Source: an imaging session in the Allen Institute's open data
# A motor cortex neuron that went quiet when its firing could earn water

A mouse was given a way to earn water with a single neuron in her motor cortex. When that cell fired strongly enough, a spout stepped towards her mouth. In the four minutes before the task began, the cell had been bursting often enough to win about half of the trials. In the first minutes of the task its burst rate was down by three quarters. It only partly recovered, and the mouse ended with 25 rewards in 126 trials.

The cortex around it did the opposite. Most of the other recorded cells became more active. As a group they responded to single half-millimetre steps of the spout. More than half fell quiet while the mouse drank, and many fired in a repeatable order when the spout was pulled away. The one cell that mattered tended to fire in its neighbours' lulls. The session hints at one reason why a neuron can be hard to bring under voluntary control: it may prefer a state of the circuit that the task itself makes rarer.

## The circuit and the task

The cells lay 125 micrometres deep in primary motor cortex, near the top of layer 2/3. Excitatory neurons in this layer feed the output neurons of layer 5. In the whisker part of motor cortex, they are also known to receive strong input from somatosensory cortex and thalamus, as do the inhibitory cells among them (Goz and Hooks, 2023, eNeuro). They are therefore well placed to register what happens to the animal as well as to shape what it does.

The mouse, an eight-month-old female, expressed the slow calcium indicator GCaMP6s in excitatory neurons. She sat head-fixed in a tube while a two-photon microscope followed 31 hand-picked cells about 19 times a second, through 4 minutes of rest, 24 minutes of task and one minute afterwards. One was the conditioned neuron. The other 30 are called its neighbours here, meaning only that they shared a field about 0.8 mm wide.

Each trial began with the spout withdrawing and a tone sounding. When the conditioned neuron's fluorescence passed a threshold, the spout advanced in steps of about half a millimetre, faster for a brighter signal and with a lag of under a tenth of a second. About eleven steps within ten seconds brought it into reach, and a lick then released water. After a reward, the next trial waited until the cell had dropped back below threshold.

Mice usually improve at this within minutes. Across 78 sessions, Daie and colleagues (2026, bioRxiv preprint) found that success rose over the first 40 trials, and that the conditioned neuron increased its activity more than the cells around it. They deliberately conditioned cells that were active but responded little to the start of a trial. How this cell was chosen, and how much practice this mouse had, are not recorded.

Below, a burst is a calcium transient peaking at least 60% above baseline, and probably reflects several spikes. Response sizes are given in standard deviations (SD) of each cell's own activity. Shaded bands in the figures are standard errors.

## The conditioned neuron moved against its neighbours

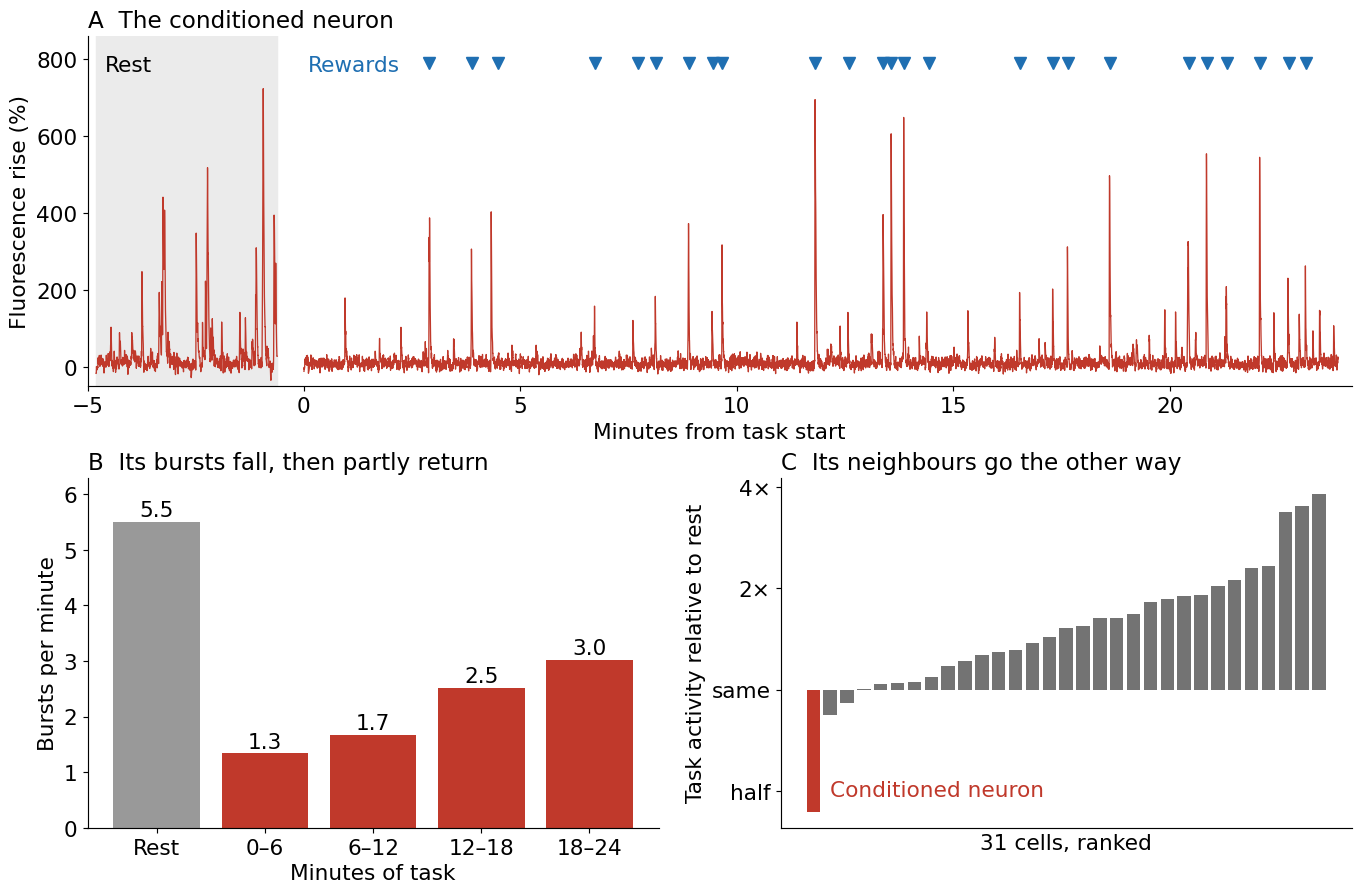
**The one cell that could win the task went quiet.** At rest the conditioned neuron produced 5.5 bursts a minute. In the first six minutes of the task it produced 1.3, and over the whole task 2.1. Its mean signal above baseline fell to 43% of the resting level, the largest fall of any cell. Meanwhile 28 of the 30 neighbours rose, 23 of them by more than a tenth, and the median neighbour was 1.5 times as active as at rest.

The fall was costly. A simulation of the spout, which reproduced the outcome of 123 of the 126 real trials, indicates that the cell's resting activity would have won roughly 40 to 55% of trials, depending on assumptions about spout speed and baseline brightness. The mouse won 20%. Most of those wins hung on a burst: 22 of the 25 came within three seconds of one.

Fading or loss of focus cannot explain the fall. The cell's largest burst during the task, about 700% above baseline, nearly equalled its largest at rest. Nor had the mouse lost interest in water. She licked within 0.15 seconds every time the spout arrived. One dull explanation does remain: four minutes of rest may have caught the cell in an unusually lively spell. The drop coincided with the start of the task, but it did not reverse in the minute after the task stopped. The neighbours then fell back to about their resting level, while the conditioned neuron burst only twice.

A change of brain state is a plausible cause. In layer 5 of motor cortex, the shift from quiet wakefulness to movement suppresses some neurons by smoothing out their large voltage fluctuations, while noradrenaline excites others (Schiemann and colleagues, 2015, Cell Reports). Something similar could have divided these superficial cells, though arousal was not measured.

**Its bursts partly returned, without clear evidence of control.** Across the four quarters of the task, the rate climbed from 1.3 to 1.7, 2.5 and 3.0 a minute. The rise is modestly supported, with 18 bursts in the first half and 33 in the second (p = 0.05). Bursts did not grow larger, and the neighbours' average activity stayed flat.

Success rose from 3 of 32 trials in the first quarter to 7 or 8 in each later quarter, which is within chance variation. The threshold was also lowered by 8% during the first half, roughly offsetting the cell's gradual dimming. The bursts showed no detectable preference for any moment in the trial, and rewards typically came almost seven seconds after the tone. The recovery could be slow reinforcement. It could equally be a cell drifting back towards its resting habits.

## Before and after a burst

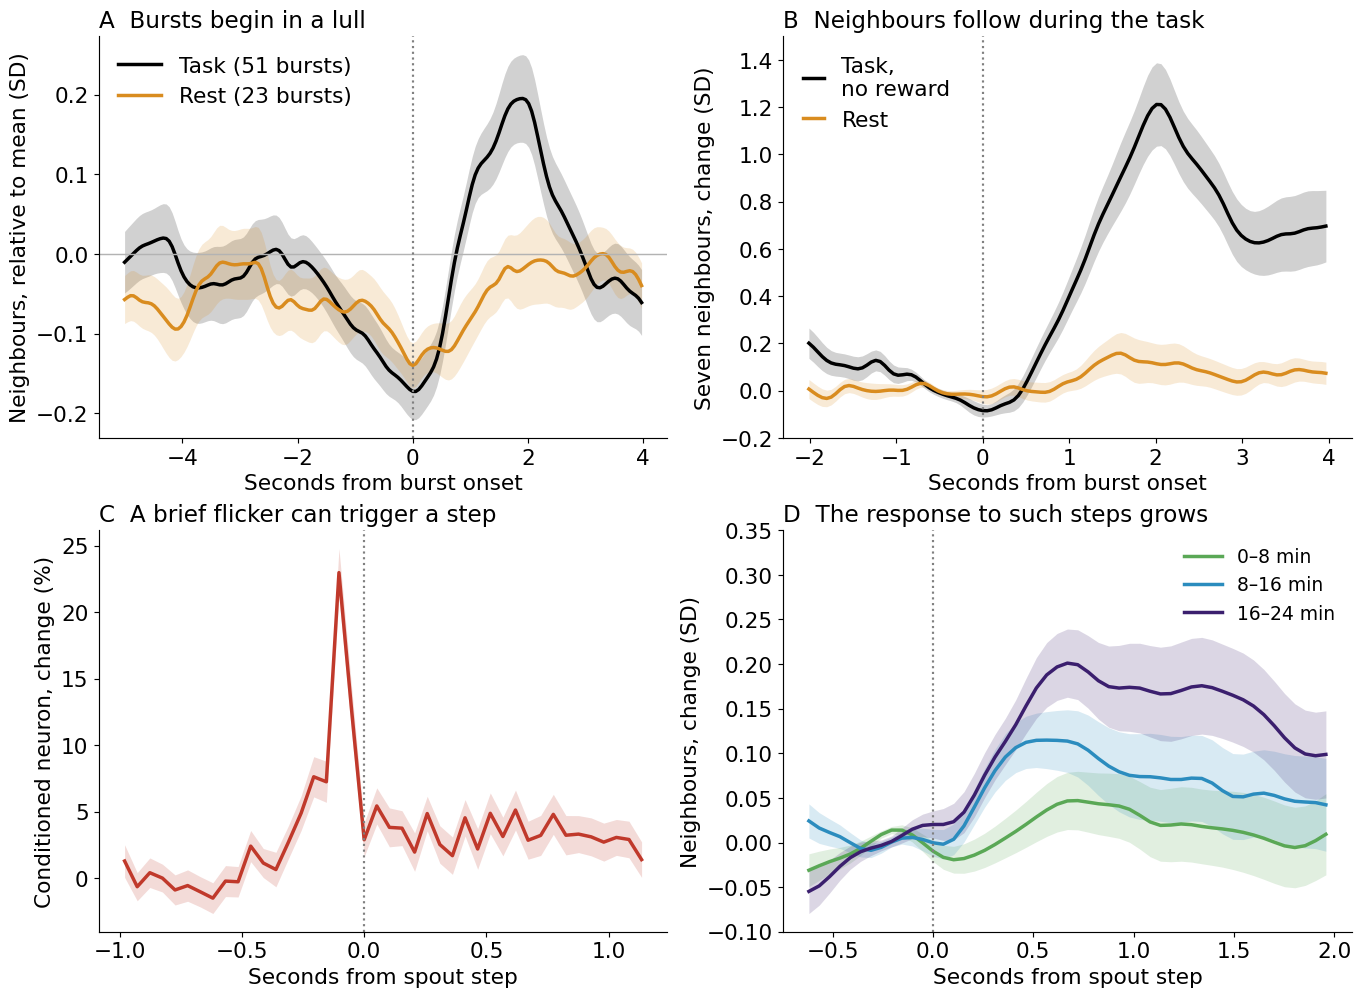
**The conditioned neuron tended to fire when its neighbours paused.** Most cells rose and fell together to some degree. The typical neighbour had a correlation of 0.24 with the average of the other cells. The conditioned neuron's correlation was −0.01 during the task, the third lowest of the 31, and −0.20 at rest, the lowest.

No general build-up announced its bursts. Instead, the neighbours' activity began to sag about a second and a half beforehand (panel A). The dip was small, about 0.1 SD, but it exceeded what occurred at matching times in other trials (p about 0.01). Of 49 bursts away from the aftermath of a reward, 24 began in the third of moments when the neighbours were quietest and only 6 in the busiest third. A weaker dip preceded bursts at rest, so the spout is unlikely to have created the relationship.

The preference was strong but not unique. Eleven neighbours also tended to begin their bursts in a lull, with dips of 0.05 to 0.12 SD, and none of them became quieter in the task. Nor does it fully explain the conditioned neuron's decline. When the neighbours were comparably quiet, it burst 3.5 times a minute in the task and 6.3 times at rest.

One possibility is that active neighbours recruit local inhibition that holds this cell down. Another is that it is driven during a particular posture or a moment of stillness. Yet it never began a new burst during the deep hush of drinking, although that amounted to little more than a minute of observation. Between one and ten seconds after rewards it burst only twice, where eight bursts were expected. That need not be an effect of the water, since unrewarded bursts were also followed by somewhat fewer than expected, four against seven.

**Neighbours followed its bursts when the spout was in play.** Between 0.7 and 2 seconds after a task burst began, the neighbours averaged 0.26 SD above the preceding lull. After bursts at rest they rose by 0.04 SD, indistinguishable from nothing.

The contrast was sharpest in seven cells that were also excited when the spout arrived at the mouth (panel B). Over the same interval they rose by an average of 0.69 SD after the 26 task bursts that earned no water, against 0.09 SD after resting bursts, even though the resting bursts were typically twice as large. The more steps a burst produced, the more they rose (rank correlation 0.68). The first spout step typically came 0.3 seconds after a burst began, and these cells reached half their peak response at about 1.3 seconds.

That is slow for direct synaptic excitation. The simplest reading is that the influence ran through the outside world: the neuron moved the spout, the mouse noticed and reacted, and the neighbours reported the sensation or the reaction. State-dependent local connections cannot be excluded, but the next finding shows that spout movement could excite the neighbours without any burst.

## The circuit came to respond more to the spout

**Single steps excited the neighbours, and increasingly so.** The threshold sat close to the noise in the fluorescence measurement. As a result, 329 of the 757 spout steps, or 43%, occurred with no detectable burst. They typically followed a flicker lasting about one image frame, far too brief for a real calcium transient, though small real events may have contributed (panel C). Much of the feedback the mouse received therefore said little about her neuron.

These accidental steps make a useful probe. After 168 well-separated ones, the neighbours rose by an average of 0.09 SD, peaking at about 0.7 seconds. The response was weak and widespread. It was positive in 27 of 30 cells but individually reliable in only a few. The most responsive cell brightened by 31% of its baseline and was halfway there in 0.3 seconds. Similar flickers during rest were followed by no rise.

A repeated small stimulus might be expected to lose its effect. This one gained. The response was 0.03 SD in the first eight minutes, 0.11 in the next eight and 0.17 in the last (panel D; p = 0.002 for the trend). The trend was upward in 25 of the 30 cells, and it was not explained by the spout's distance or by the gap since the previous step. The cells had not simply become more responsive to everything, because their response to the start of a trial after a miss stayed near 0.1 SD.

The mouse may have been learning that a step promises water, and attending or reacting to it more. Steps did become a better guide, because accidental ones halved in number between the first eight minutes and the last. A rival is a passing boost in expectation after each reward, since rewards were scarcest early on. Allowing for the time since the last reward weakens the trend, though it generally survives (typically p = 0.01), so a slow change is the better fit. Whether the cells were registering sound, whisker touch or a small movement of her own is unknown.

## Drinking and its interruption

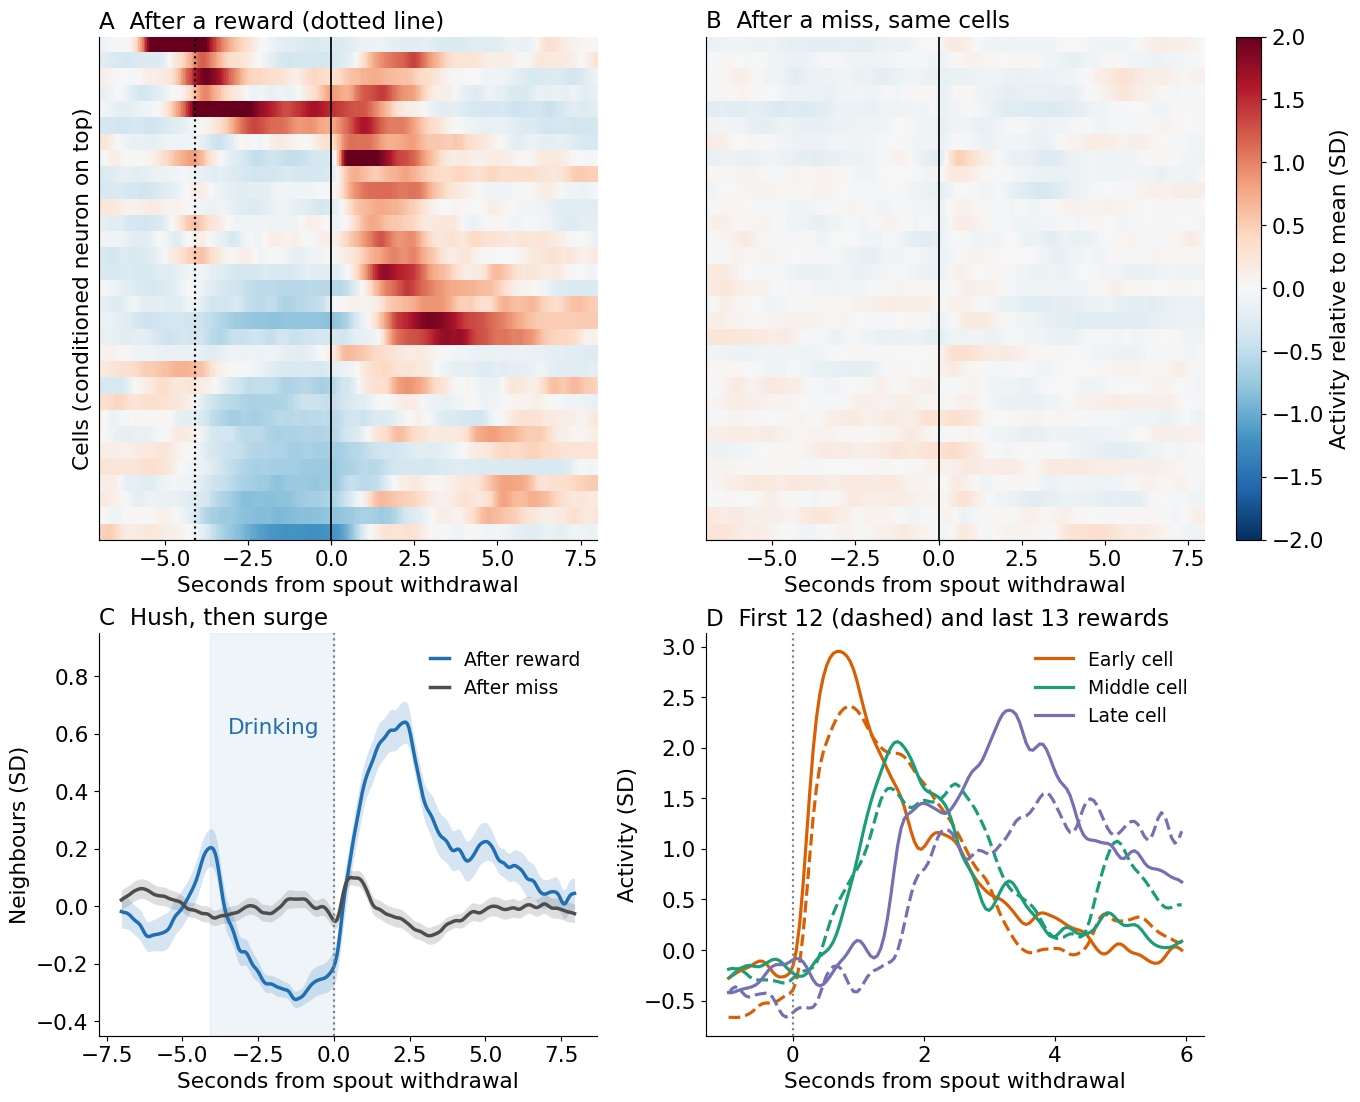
**Drinking hushed more than half the cells.** After each reward the mouse licked about 7.5 times a second. Despite this vigorous movement, 17 of the 30 neighbours dropped reliably below their usual activity, and 13 did so even when compared with the seconds just before the reward. Between 1.5 and 3.5 seconds into drinking, the median suppressed cell retained only 14% of its usual signal above baseline. Fifteen of the 17 were quieter than they had been at rest. As a group they dipped on all 25 rewards.

Just two cells were reliably excited, each to about three times its average level. One switched on as the spout arrived, and the other built up during the licking. Licking shifted the brain by about a micrometre in depth, but the effect of such shifts at other times accounts for only a tenth of the suppression.

Few of these cells thus seem likely to drive the tongue. A plausible guess is that most are concerned with limb movements, posture or exploration, which may stop while the mouse drinks. Active inhibition during consumption would look the same.

**Taking the spout away set off the largest shared response.** About four seconds after each reward, usually with the mouse still licking, the spout withdrew for the next trial. Over the next few seconds, 18 of the 30 neighbours were more active than at the same point after a miss, and only two were less active. The neighbours averaged 0.47 SD above their mean, against −0.02 SD after a miss (panels A to C). The tone was the same in both cases. The conditioned neuron took no part, as expected if it was chosen for ignoring the start of a trial. This dependable wave of activity therefore did nothing to earn the next reward.

The surge followed the withdrawal more closely than it followed the water. On seven occasions the conditioned neuron's lingering signal held up the withdrawal by about 0.7 seconds, and the surge came about as much later. It was not merely a rebound from suppression, since only 7 of the 18 cells had been among those reliably hushed. Nor did a long retreat of the spout suffice: after 19 misses in which it had advanced seven to ten steps, activity averaged just 0.06 SD.

In two of those misses, the spout stopped about one step short and the mouse touched it with her tongue but got no water. Both were followed by surges, of 0.71 and 0.36 SD. This hints that the trigger was losing a spout within reach, although four misses with no recorded contact were followed by surges in the same range.

The cells joined in order. Among 14 that began their rise after withdrawal, the earliest reached half its peak in 0.2 seconds and the latest in 1.7 seconds. Their peaks spread from 0.8 to 3.4 seconds. The order in the first 12 rewards predicted the order in the last 13, with a rank correlation of 0.78 (panel D shows three examples). The earliest cells included the two that responded most to single steps, and may be registering the spout's motion. The later ones may accompany a habitual chain of actions, such as ending the licking and shifting the paws.

Measured brain motion accounts for about 4% of the surge. Stray light from surrounding fibres is harder to dismiss. Removing the signal common to all cells, a harsh test that also removes real shared firing, leaves six cells with a reliable increase. The number taking part is therefore uncertain, although one common background signal could not produce their different timings.

Most cells kept their role in the whole cycle of arrival, drinking and withdrawal. A cell's average time course in early rewards matched that in late rewards with a median correlation of 0.86. Alternating rewards gave 0.84, and comparisons between different cells gave 0.37.

## What this session suggests

In this mouse, a sample of cells in the upper layer of motor cortex was strongly organised around the spout: its approach, its use and its loss. The conditioned neuron stood apart, perhaps partly by the experimenter's choice. It alone lost more than half its resting activity, it favoured the pauses of the cells around it, and it ignored their largest shared event.

The guess that ties these observations together is that engaging with the task worked against the cell. Bursts moved the spout, movement roused the neighbours, and roused neighbours went with fewer bursts. Noise added false steps that roused them as well. This can be only part of the story, because other cells that favoured lulls were not quietened, and the conditioned neuron partly recovered while its neighbours stayed as busy as before. A cell so weakly tied to its population may also be slow to change. Modelling and recordings from visual cortex have linked weak population coupling with more stable responses (Sweeney and Clopath, 2020, eLife), although that link was not tested here.

The evidence is 31 selected cells, 25 rewards and one afternoon. The mouse could not run, and her limb movements, whisking and pupil were not available, so sensation, action and arousal cannot be separated. The guess does make a testable prediction: if long spells of rest and task were alternated, a cell like this should fall quiet each time the task began and recover during each rest.

